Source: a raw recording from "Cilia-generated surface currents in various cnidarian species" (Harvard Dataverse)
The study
Live cnidarians of many groups (corals, anemones, octocorals, hydrozoans, jellyfish and others) were filmed after a concentrated suspension of fluorescent beads was applied, to trace any water movement along the body surface. There are usually three specimens or colonies per species; no treatments or controls are recorded.

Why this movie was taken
It is one recording of many in this survey, showing Isis hippuris colony #3. This is a gorgonian octocoral, with branches bearing retractile eight-tentacled polyps (general knowledge). Beads are 63-75 µm; when they were applied is not recorded. Magnified colour video under red fluorescence lighting: beads are bright dots or clumps, and discs when out of focus. Cilia are not labelled and no tissue stain is recorded, so tints depend on the lighting. Beads can also move by sinking, leftover flow or animal movement, and can stick in mucus. Whole-view shifts and focus or brightness changes can come from the camera or operator. Orientation and µm/pixel are unknown; glow enlarges beads. The round black border is the edge of the optics. Excerpt of 300 frames, 0.1668 s apart (one in 5 kept), from 41.0 to 90.9 s of a 147 s video, chosen for a steady view; dark margins cropped, contrast unchanged.

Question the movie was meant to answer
Do beads on or near the colony surface move, and if so, where, in what direction and how fast?

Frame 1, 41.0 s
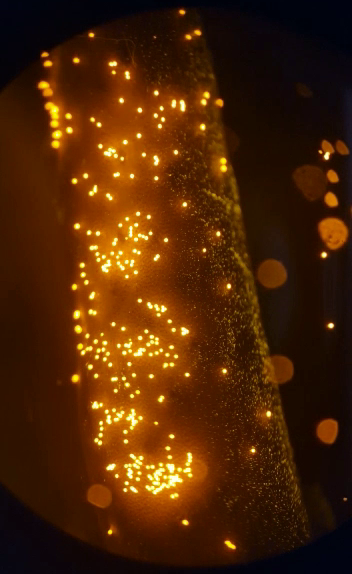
The subject is a branch of *Isis hippuris*, a colonial octocoral. In this species, as known from other work, a jointed axis of calcite and protein is wrapped in thick living coenenchyme, stiffened by calcite sclerites and threaded by gastrodermal canals that connect the polyps. Each polyp can spread eight pinnate tentacles or withdraw into the coenenchyme. Many cnidarian epithelia carry cilia and secrete mucus, which together can move water and clear sediment. The beads test whether this outer epithelium drives such a flow. They are large, heavy loads compared with cilia, so they would report fairly strong transport and could miss a weak current.

The colony now looks contracted: no tentacle crown projects from the surface or along the branch edges, so the polyps are probably withdrawn. Many beads rest on the coenenchyme, singly and in dense patches along one side of the branch, while the opposite flank holds few. Settling, surface relief, mucus or earlier transport could each produce that patchiness. The fine speckling on the sparse flank may be sclerites or symbiont-bearing tissue, but nothing here identifies it. Blurred beads beside the branch lie outside the focal plane and can serve as a comparison for background drift. One frame cannot show whether the surface is moving anything.

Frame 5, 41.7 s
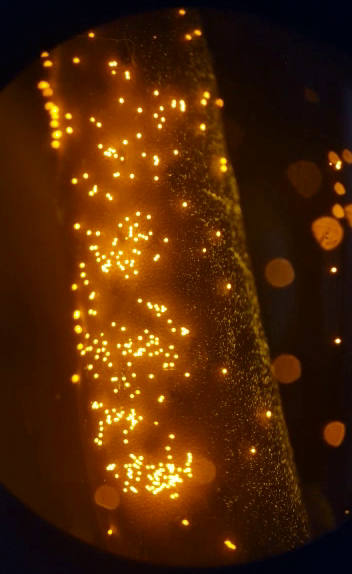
The coenenchyme is not carrying its bead load at any visible rate over these 0.7 s. Single beads and dense patches keep their positions relative to each other and to the speckled tissue, and the branch neither bends nor contracts. Surface cilia may be inactive, beating too weakly, or working beneath beads held by their own weight or by mucus; immobility alone cannot separate these.

The surrounding water is moving, however. Several beads off the branch drift steadily away from the speckled flank, and sharply focused ones also descend along the branch, probably through sinking added to flow. Two large out-of-focus discs instead shift slightly toward the branch. Because the colony stays fixed, camera motion cannot explain this, and the opposing paths suggest shear or a slow eddy between depths. Residual flow from bead application could cause that, so it is not evidence of pumping by the coral. No polyp emerges, leaving no sign of tentacle-driven stirring.

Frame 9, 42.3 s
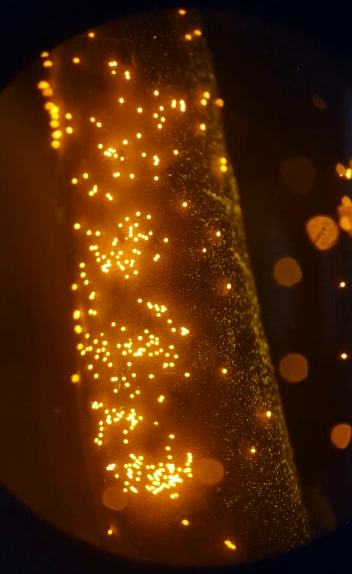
The coenenchyme still holds its beads, while the water in front of it keeps moving. Two blurred beads overlying the branch shift toward the speckled flank, even as the surface beads beneath them, including the dense lower patch, stay in place. The blurred beads must lie in front of the tissue, so the flow bypasses the attached or resting load. Other blurred beads beyond the flank drift the same way at a similar rate, about 4% of the branch width in 0.7 s. That similarity over and beyond tissue favours a broad residual current over ciliary pumping, which should be strongest close to the epithelium.

Two sharp beads off the branch again descend along it at nearly equal speeds, but similarly placed blurred ones barely do. My earlier preference for sinking is therefore weaker, and depth-dependent flow could explain both paths. No polyp emerges and the branch does not contract, so neither visibly drives this motion.

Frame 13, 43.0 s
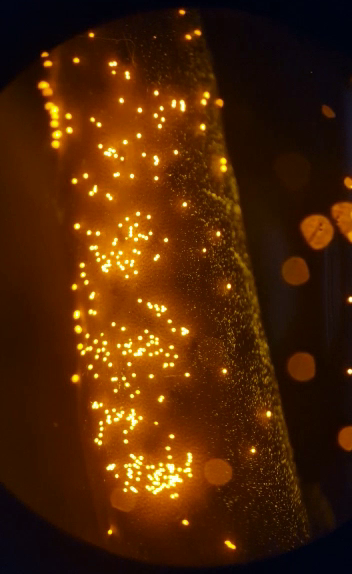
The coenenchyme still carries no bead along its surface. The dense patches and the lone beads on the speckled flank hold their places, so any ciliary drive remains too weak to shift this settled or mucus-held load. No polyp opens and the branch does not contract.

The water beyond the epithelium now looks layered. Sharp beads off the branch move fastest, away from the flank and down its length, covering about 9% of the branch width in 0.7 s. A slightly blurred one descends less, and more blurred ones, including those in front of the tissue, mainly drift sideways at about half that pace. The largest discs move toward the branch nearly as fast as those blurred beads move away from it. Since blur roughly tracks distance from focus, this pattern supports depth-dependent shear, perhaps one slow eddy left by bead application. Uniform sinking alone cannot explain it, though sinking may contribute. No moving bead is clearly within the thin layer next to the epithelium where ciliary flow would be strongest, so weak local pumping remains untested.

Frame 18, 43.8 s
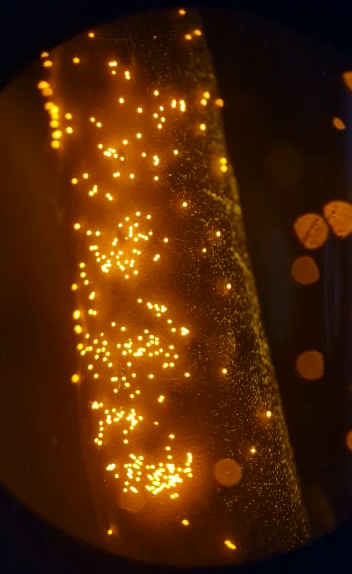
The coenenchyme still holds its whole bead load in place, with no creep in either the dense patches or the lone beads on the speckled flank. The tissue neither bends nor opens a polyp, so it gives no sign of mechanical stirring.

The surrounding water adds support for a layered circulation. Blurred beads in front of the branch move toward the speckled flank while those beyond it move away in parallel, about 5% of the branch width in 0.8 s. A slightly blurred bead near the upper branch also descends. The large discs travel the opposite way at close to the same pace, and the faintest, most defocused disc moves toward the branch fastest of the inward beads while rising along it. Another large disc begins to enter from open water beside the upper branch. Sinking alone cannot make beads both rise and descend, so a slow eddy, probably left by bead application, fits better. Motion this steady and shared over and beyond the tissue gives no reason to invoke cilia. The sharpest drifting beads have now left view, so the fastest outward layer is no longer sampled.

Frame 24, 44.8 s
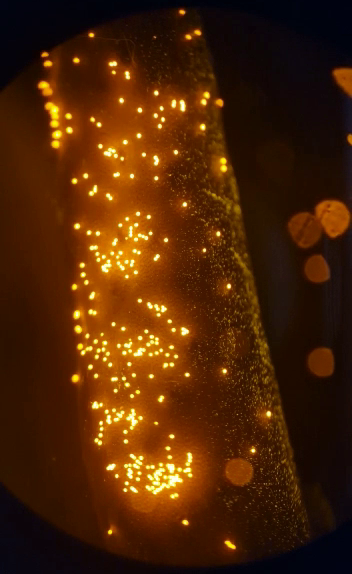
The coenenchyme still holds its beads, and no polyp opens or stirs the water. A typical settled bead has shifted by only a few per cent of its diameter in nearly 4 s, so any surface transport of this load is around 1 µm/s or less. In black corals, cilia drive the water next to the tissue at about 270-340 µm/s on average (PMC13319206), but beads stuck in mucus or resting in surface relief could stay put even above a beating epithelium, so this limits transport, not ciliary activity.

The water keeps its layered pattern. Blurred beads in front of the branch and beyond the speckled flank still drift outward together at about 6% of the branch width per second, close to their earlier pace. Those beyond the flank now also rise slightly, while a sharper bead descends as it leaves and the large discs continue toward the branch. This steadiness favours a persistent background circulation over a brief disturbance, though its source remains unseen.

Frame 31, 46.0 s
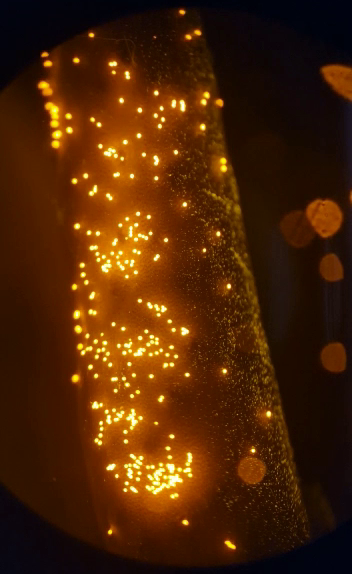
The coenenchyme still moves none of its load: the dense patches and the lone beads on the speckled flank hold their places through another 1.2 s, and no polyp opens. The contrast with the water is large. The blurred bead in front of the lower branch and two beyond the flank drift outward by about 6-8% of the branch width. That is roughly two sharp-bead widths per second, or at least about 0.1 mm/s because glow enlarges the beads. Flow at this speed evidently does not dislodge the settled beads, probably because water slows near the surface and weight or mucus holds them.

The opposing layer persists too. The overlapping pair of large discs and another higher up move toward the branch. One of the pair grows dimmer and slightly broader, suggesting it is also moving away from the focal plane. Depth motion would suit a three-dimensional eddy, although sinking along the viewing axis is possible. Neither points to ciliary pumping.

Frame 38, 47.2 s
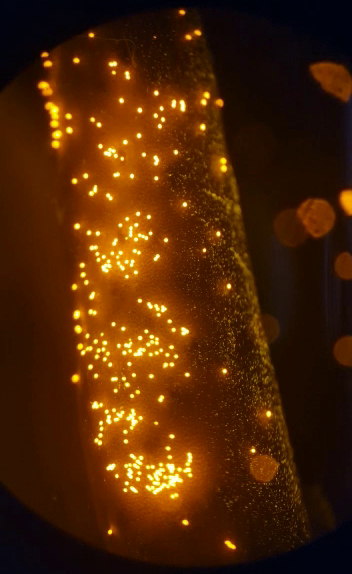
The coenenchyme still shows no transport of its settled beads. Even the isolated ones on the speckled flank, where neighbours could not wedge them in place, stay put, and no polyp opens.

Water meanwhile continues across that flank and off it. A very faint, strongly blurred bead, traceable over the tissue as a dim disc before this, clears the edge midway down the branch. It is therefore suspended in front of the epithelium. It moves outward at about 7-9% of the branch width per second, somewhat faster than the blurred bead over the lower branch (about 6%), and its path bends gradually up the branch. The bend began over tissue rather than at the edge. Such a gradual change, with speed differing between tracers, favours a broad current with internal shear over local ciliary pumping.

The return stream also persists: the large overlapping pair keeps approaching the branch, joined by a brighter, smaller bead entering from open water. Inward flow is therefore not confined to the most defocused beads, which weakens my earlier use of blur to order the layers. Opposing streams still fit a slow eddy.

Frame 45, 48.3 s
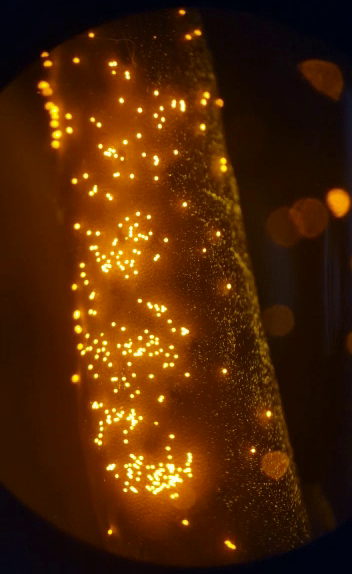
The coenenchyme still moves none of its settled beads, in patches or alone, and no polyp opens, so this load still shows no surface transport.

Water in front of it keeps streaming toward the speckled flank. The leading blurred bead over the lower branch advances about 6% of the branch width per second. The second, which began near the opposite, loaded edge, has now crossed in front of the lowest dense patch and shows as a faint disc beside it. It has passed over many settled beads without dislodging them. Midway down, the bead that left the tissue edge stands clear of it, moving outward and up the branch. All three are seen over tissue on their way, so the outward stream runs in front of the branch.

The return stream continues at roughly 4-6% of the branch width per second. The large pair and the uppermost disc dim as they approach, and the brighter of the pair loses its internal texture, which strengthens the case for motion along the viewing axis. A three-dimensional residual eddy remains more likely than ciliary pumping.

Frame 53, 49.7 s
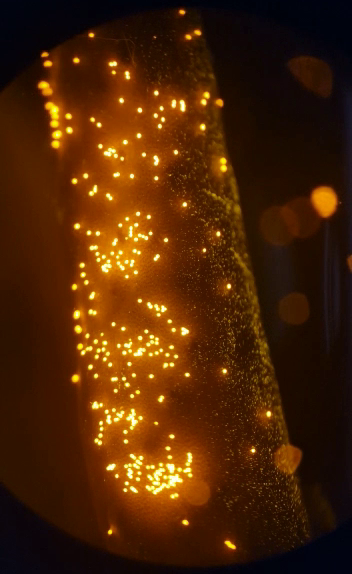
The coenenchyme still holds its settled beads in place as suspended beads pass over them. The faint disc beside the lowest dense patch has moved outward relative to that patch, confirming that it is suspended in front rather than attached. Another blurred bead now straddles the edge of the speckled flank at about 5% of the branch width per second, with no clear acceleration or turn there. Flow organised by cilia at this surface might be expected to follow the epithelium instead, though these defocused beads may be too far in front to sense it. No polyp opens.

The opposing streams now also separate along the branch: beads beside the lower half drift outward, the midway one also rising, while those beside the upper half move inward. My depth-layered picture is therefore incomplete; an eddy turning partly in the plane of view fits too. The brightest inward bead outpaces the dim pair, so speed still varies within that stream, probably with depth.

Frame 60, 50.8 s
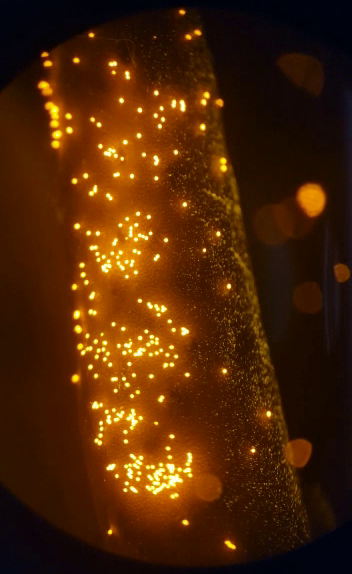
The coenenchyme still holds its settled beads while a suspended bead crosses the speckled flank and nearly clears its edge, keeping about 5% of the branch width per second with no deflection along the epithelium. The blurred bead by the lowest dense patch follows a nearly parallel path, outward and slightly up the branch. Such shared paths fit water carrying both beads past the tissue better than a current organised at the flank's surface, although their distance from it is unknown. No polyp opens.

The newest bead from open water moves toward the branch and down it, while the midway bead almost beneath it moves outward and up. Two nearly opposite paths so close together in the view most likely lie at different depths, so depth shear matters here and an eddy confined to the plane cannot explain the pattern alone. The brightest inward bead still travels about twice as fast as the dim pair.

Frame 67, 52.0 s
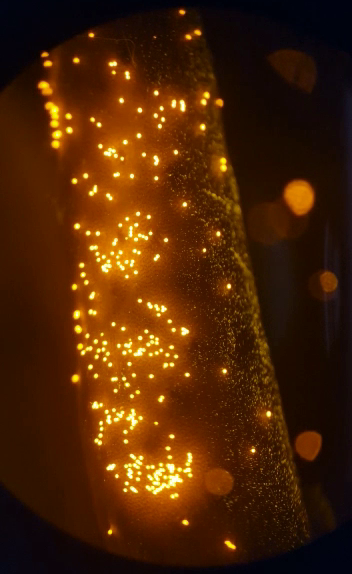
The coenenchyme keeps nearly all its settled beads in place, but one bead near the loaded edge slips outward by a small fraction of its diameter. Its neighbours stay still, so this looks like a local adjustment of bead or mucus rather than transport along the epithelium. No polyp opens to stir the water. Just beyond the speckled flank, the midway bead moving outward and up crosses the newer bead moving toward the branch and down, until their images overlap. Neither visibly turns or slows, which strengthens the case that they travel in opposing water layers at different depths. Farther down, the bead that was straddling the tissue edge is now clear of it, still outward and up at roughly 6% of the branch width per second, so leaving the epithelium did not change its pace.

I should qualify my preference for a residual eddy. In the stony coral Porites, surface cilia drive vortices about 0.2-0.5 mm across (PMC7200650). The motion here is coherent over distances comparable with the whole branch width, many times that size, and shows no turning at the flank. The drifting beads may still be too far away to sense cilia.

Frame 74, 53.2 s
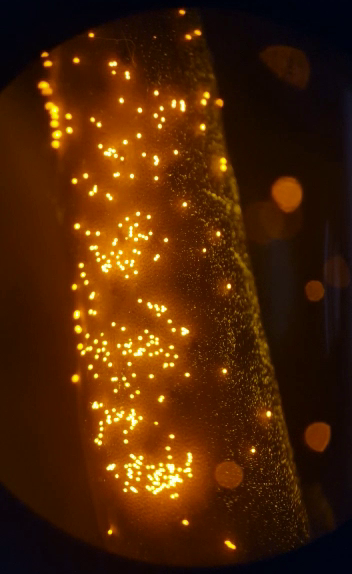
The coenenchyme holds nearly all its settled beads, although a second bead near the loaded edge starts to slip outward by a small fraction of its diameter while its neighbours stay put. No polyp opens, and opposing streams slide past each other beyond the flank. The two overlapping beads have now separated on their original headings: the fainter continues outward and up, the more compact one toward the branch and down. Passing without deflection supports water layers at different depths rather than one planar vortex.

The bead beside the lowest patch and the one beyond the lower flank make nearly identical outward-and-upward steps, at about 6% of the branch width per second. Water over tissue and off it therefore shares one motion, with no sign that this epithelium adds to it.

The compact bead descends while the more blurred ones mostly rise, much as the sharpest beads did earlier, so descent may belong to a layer near the focal plane. Because that bead is approaching the flank, it may yet test whether flow turns close to the tissue.

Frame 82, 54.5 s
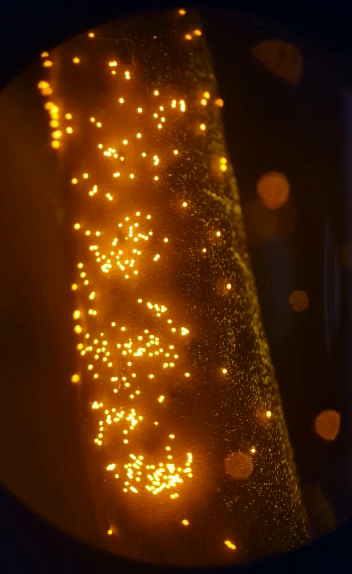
The coenenchyme lets one bead near the loaded edge slip further outward, now about half a bead diameter from its start, while nearly all the rest stay in place. At roughly 10 µm/s and alone, the slip suggests a bead settling or mucus yielding, not a moving sheet. Meanwhile the water beyond gradually changes heading. The bead in front of the lower branch and the one beyond the lower flank now rise about as much as they move outward, whereas earlier they travelled mainly outward. Their pace stays near 6% of the branch width per second. Because the path has steepened both over tissue and off it, the turn probably belongs to a broad circulation rather than to flow guided by this epithelium.

The compact bead is a better approach to the surface but not yet a test of it. It has closed from about a third to a quarter of a branch width from the flank, still inward and downward at a steady rate, with no slowing or turn. It also dims, so it may be leaving the focal plane and could pass in front of or behind the branch. The brightest inward bead rises slightly instead, again suggesting different water layers. No polyp opens.

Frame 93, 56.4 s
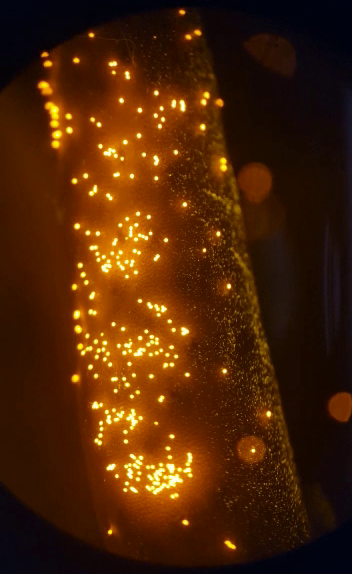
The coenenchyme still holds its settled load: a blurred bead drifts in front of an isolated bead on the speckled flank, and the one on the tissue stays in place. No polyp opens.

The water's turn along the branch strengthens. The overlying bead and the one beyond the lower flank now rise more than they move outward, still at about 6-7% of the branch width per second. The brightest inward bead also rises as it reaches the upper flank edge, without visibly slowing, and it broadens as it dims, as expected if it is moving away from the focal plane. The uppermost inward disc also rises but has slowed to about half its entry speed, so the return stream is not uniform.

The compact bead fades from view within about a second, well short of the flank and with little broadening, so its approach cannot test near-surface flow. Defocus should spread its image, so it probably left the excitation light, perhaps into the branch's shadow. Dimming alone is therefore an unreliable sign of depth motion unless the image also broadens.

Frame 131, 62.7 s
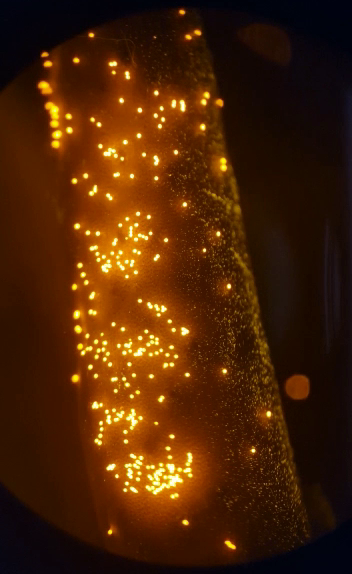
The coenenchyme keeps its lone beads in place as water sweeps over the speckled flank, and only a few beads in the loaded patches shift by a fraction of a diameter. The blurred bead in front of the lower branch passes over two isolated beads without shifting either, then clears the tissue edge, rising more than it moves outward. Its pace of about 6-7% of the branch width per second shows no abrupt change there. The disc shrinks slightly, so the bead is probably nearing the focal plane, but its distance from tissue remains unknown.

The bright inward bead meets the upper flank still rising, and the branch edge cuts across its image before it vanishes. The dim pair fades away at the edge in the same manner. They evidently pass behind the branch. Outward water in front and inward water behind explains how opposing streams cross without deflection.

Higher up, the uppermost inward disc slows smoothly and comes to rest by about 62 s, short of the flank, then keeps constant brightness. It has probably touched and stuck to something out of focus, perhaps the vessel wall, so its halt need not mean the water stopped. No polyp opens.

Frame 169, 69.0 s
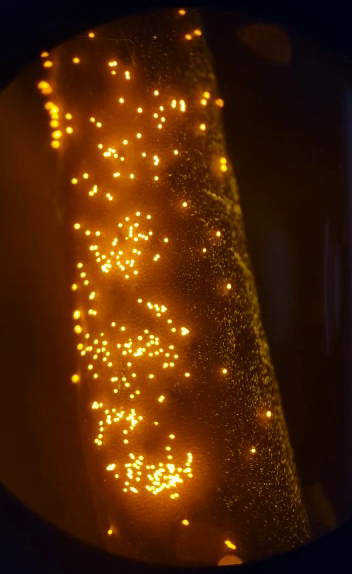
The coenenchyme still holds most of its settled beads almost motionless over 6.3 s. A few in the loaded patches shift by up to roughly a quarter of a diameter, in differing directions, which suggests local resettling rather than a shared surface current. No polyp opens.

The surrounding circulation continues, but its heading changes again. The bead that cleared the lower flank leaves for open water at about 6-7% of the branch width per second, while its rise weakens until it moves mainly outward. A much fainter bead that emerges over the flank farther up follows a similar curve, rising and then bending outward, slightly faster. The current is therefore not simply turning ever more along the branch; both beads may be reaching a different part of the eddy, or the eddy may be shifting.

A faint bead enters inward and downward, then fades before reaching the flank, so my earlier statement that inward and outward streams both rise was too general. This path again fits opposing water layers. Two blurred beads appear over the lowest end of the branch and rise, one much more defocused, probably new suspended tracers in front of the tissue. None tests flow close to the epithelium.

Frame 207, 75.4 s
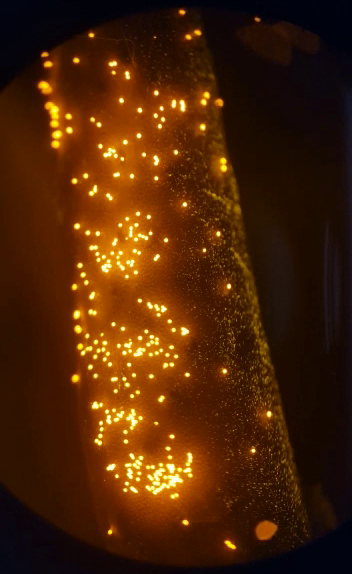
The coenenchyme still holds nearly all its settled beads while suspended ones pass over it: the bright blurred bead at the branch's lower end crosses an elongated settled clump without displacing it. This confirms that it is suspended in front of the tissue. Its path bends from rising and outward to mainly outward, at about 4% of the branch width per second. The much larger, fainter disc that entered with it instead keeps rising along the branch at a similar pace. Being more defocused, it probably lies at another depth, so water in front of the tissue is itself layered. No polyp opens.

Near the upper flank, a compact bead enters and moves outward and downward at roughly 10% of the branch width per second, resembling the earliest sharp beads. A fast outward layer therefore probably persists, while a blurred disc enters inward, again indicating opposing layers. The disc that halted in this same area earlier has not moved, with constant brightness, so it is probably stuck to something outside the focal plane. Not every blurred disc reports flow.

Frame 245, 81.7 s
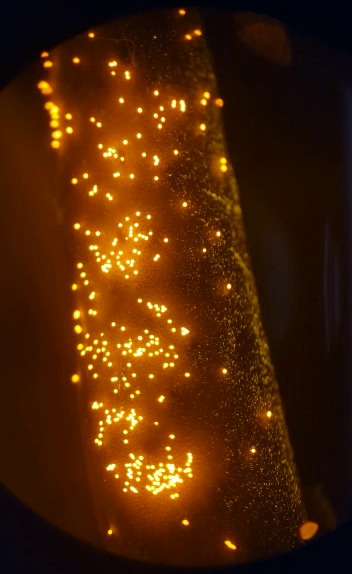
The coenenchyme still holds its settled load: most beads match their earlier positions to within a few per cent of a diameter over 6.3 s, and the few that shift do so by about a fifth of a diameter or less. No polyp opens.

Water in front of the tissue splits into diverging paths. The bright blurred bead at the branch's lower end moves outward to the flank edge at a steady 4% or so of the branch width per second, its slight rise levelling off into a slight descent. The large faint disc rises along the branch at a similar pace and stops moving outward, while a small faint disc over the tissue heads outward and up at about 6%. Beads over the same stretch of epithelium thus take different courses, as expected of water layers at different distances rather than one sheet driven by the surface; sinking may add to the bright bead's descent.

Near the upper branch, the compact bead leaves quickly outward. The blurred inward disc slows and comes to rest almost on top of the one that halted earlier, so it too has probably stuck to something out of focus.

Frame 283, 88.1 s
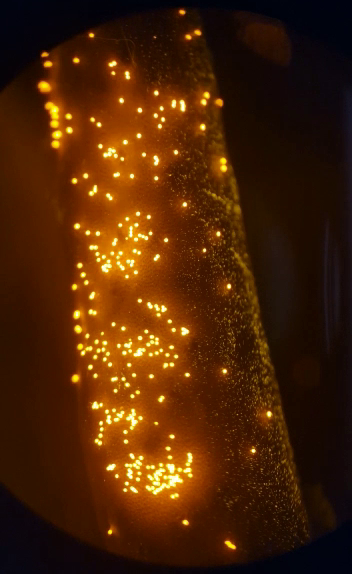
The coenenchyme keeps most of its settled beads in place for another 6.4 s, and no polyp opens. A few beads on the loaded side shift by up to about a quarter of a diameter in differing directions, and a defocused bead on that margin tucks closer against its neighbour. Such scattered adjustments are not a shared surface transport. Epithelial cilia may still beat beneath beads held by weight or mucus.

The water continues to circulate in front of it. The bright blurred bead leaves the lower flank moving outward and slightly down the branch at about 4% of the branch width per second. The small faint disc, which had been rising over the tissue, clears the flank farther up and moves outward and up, slowing from about 5% to 4%. The large faint disc, still over the tissue, now travels up the branch and away from the speckled flank, toward the loaded side, at about 4%. Water in front of the branch is therefore not all moving outward. Opposite sideways motion above one epithelium, in beads of different blur, fits a three-dimensional circulation with depth shear.

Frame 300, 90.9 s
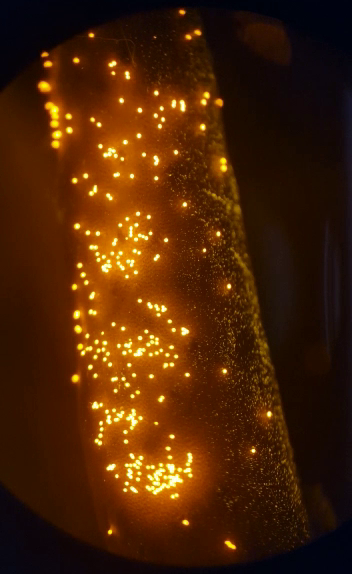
The coenenchyme ends the excerpt with its settled beads still in place, in patches and singly, and no polyp has opened. Through the whole recording this epithelium shows no shared transport of its surface load; the few beads that moved did so by about a bead diameter at most, in differing directions. Cilia could still beat beneath beads held by weight or mucus, or drive a thin flow that these large tracers do not sample.

The surrounding water is still moving in two ways. Beyond the speckled flank, the faint blurred disc continues outward and up the branch at nearly 4% of the branch width per second, without turning. In front of the tissue, the large faint disc still moves up the branch and toward the loaded side at a similar pace. Both are slower than most earlier tracers, so a residual eddy may be decaying, but two tracers at unknown depths cannot separate decay from slower layers. Movement past tissue that holds its own beads fits background circulation better than pumping by the coral, though the source of the flow was never seen.

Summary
*Isis hippuris* presented a quiet, apparently contracted surface: no tentacle crown opened and the branch did not bend between 41.0 and 90.9 s. Its coenenchyme, which in this species surrounds a jointed axis and links the polyps through canals, kept almost its whole bead load in place. A few beads, mostly on the loaded side, slipped by a fraction of a bead diameter, about one diameter at most, at different times and in differing directions.

The surrounding water moved throughout. Blurred beads drifted outward in front of the tissue and past the speckled flank, while others approached the upper branch and passed behind it (56-62 s); two crossed without deflection at 52-53 s. The outward stream turned along the branch at 54-63 s, then back outward. After 75 s, tracers in front of the tissue diverged, and one moved up the branch and back toward the loaded side. Two inward discs beside the upper branch slowed and stopped, near 62 and 82 s, probably stuck to something out of focus. Most tracers covered 4-8% of the branch width per second, and the last ones about 4%. A broad, possibly decaying eddy from bead application, with some sinking, is the likeliest explanation, but its source was never seen. Ciliary activity remains unmeasured.

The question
Partly answered. Beads on the surface were not transported: the median net shift over 50 s was about 3% of a bead diameter, and even the largest averaged only about 1-2 µm/s. One margin bead briefly reached about 10 µm/s (53-54 s). Beads in nearby water did move, outward over and beyond the speckled flank (44.8, 50.8 and 62.7 s) and inward beside the upper branch (44.8-58 s), mostly at 4-8% of the branch width per second, roughly 0.1-0.2 mm/s. Brief sharp beads exceeded 10%. Speeds and headings changed gradually, not abruptly at the tissue edge, which favours background flow. No tracer was shown to lie close to the epithelium, so weak ciliary flow is neither shown nor excluded. The two other colonies recorded also hold nearly all their settled beads in place.

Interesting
1. Settled beads form dense patches separated by sparse zones along one side of the branch. Polyp apertures, relief or sticky mucus could retain them, or beads may simply have landed there. The pattern is clear, its cause is not. Map polyps and stain mucus, then reapply beads with the branch rotated.

2. Suspended beads passed over settled ones, even isolated ones, without shifting them (56-63 s), yet a few beads on the loaded side slipped on their own. Mucus that grips and locally yields could explain both, but weight, slow water near the surface and resettling may suffice. I am confident of retention and of the slips, not of adhesion. Apply calibrated flow before and after gentle mucus removal, using neutrally buoyant beads and dead tissue as controls.

3. No polyp opened for 50 s. The colony may be disturbed or resting, so this surface may not represent a feeding colony. Absence of visible tentacles is clear; withdrawal is likely, its cause a guess. Film before bead application and through recovery, with food cues, using small tracers and high-speed imaging of cilia in both states.

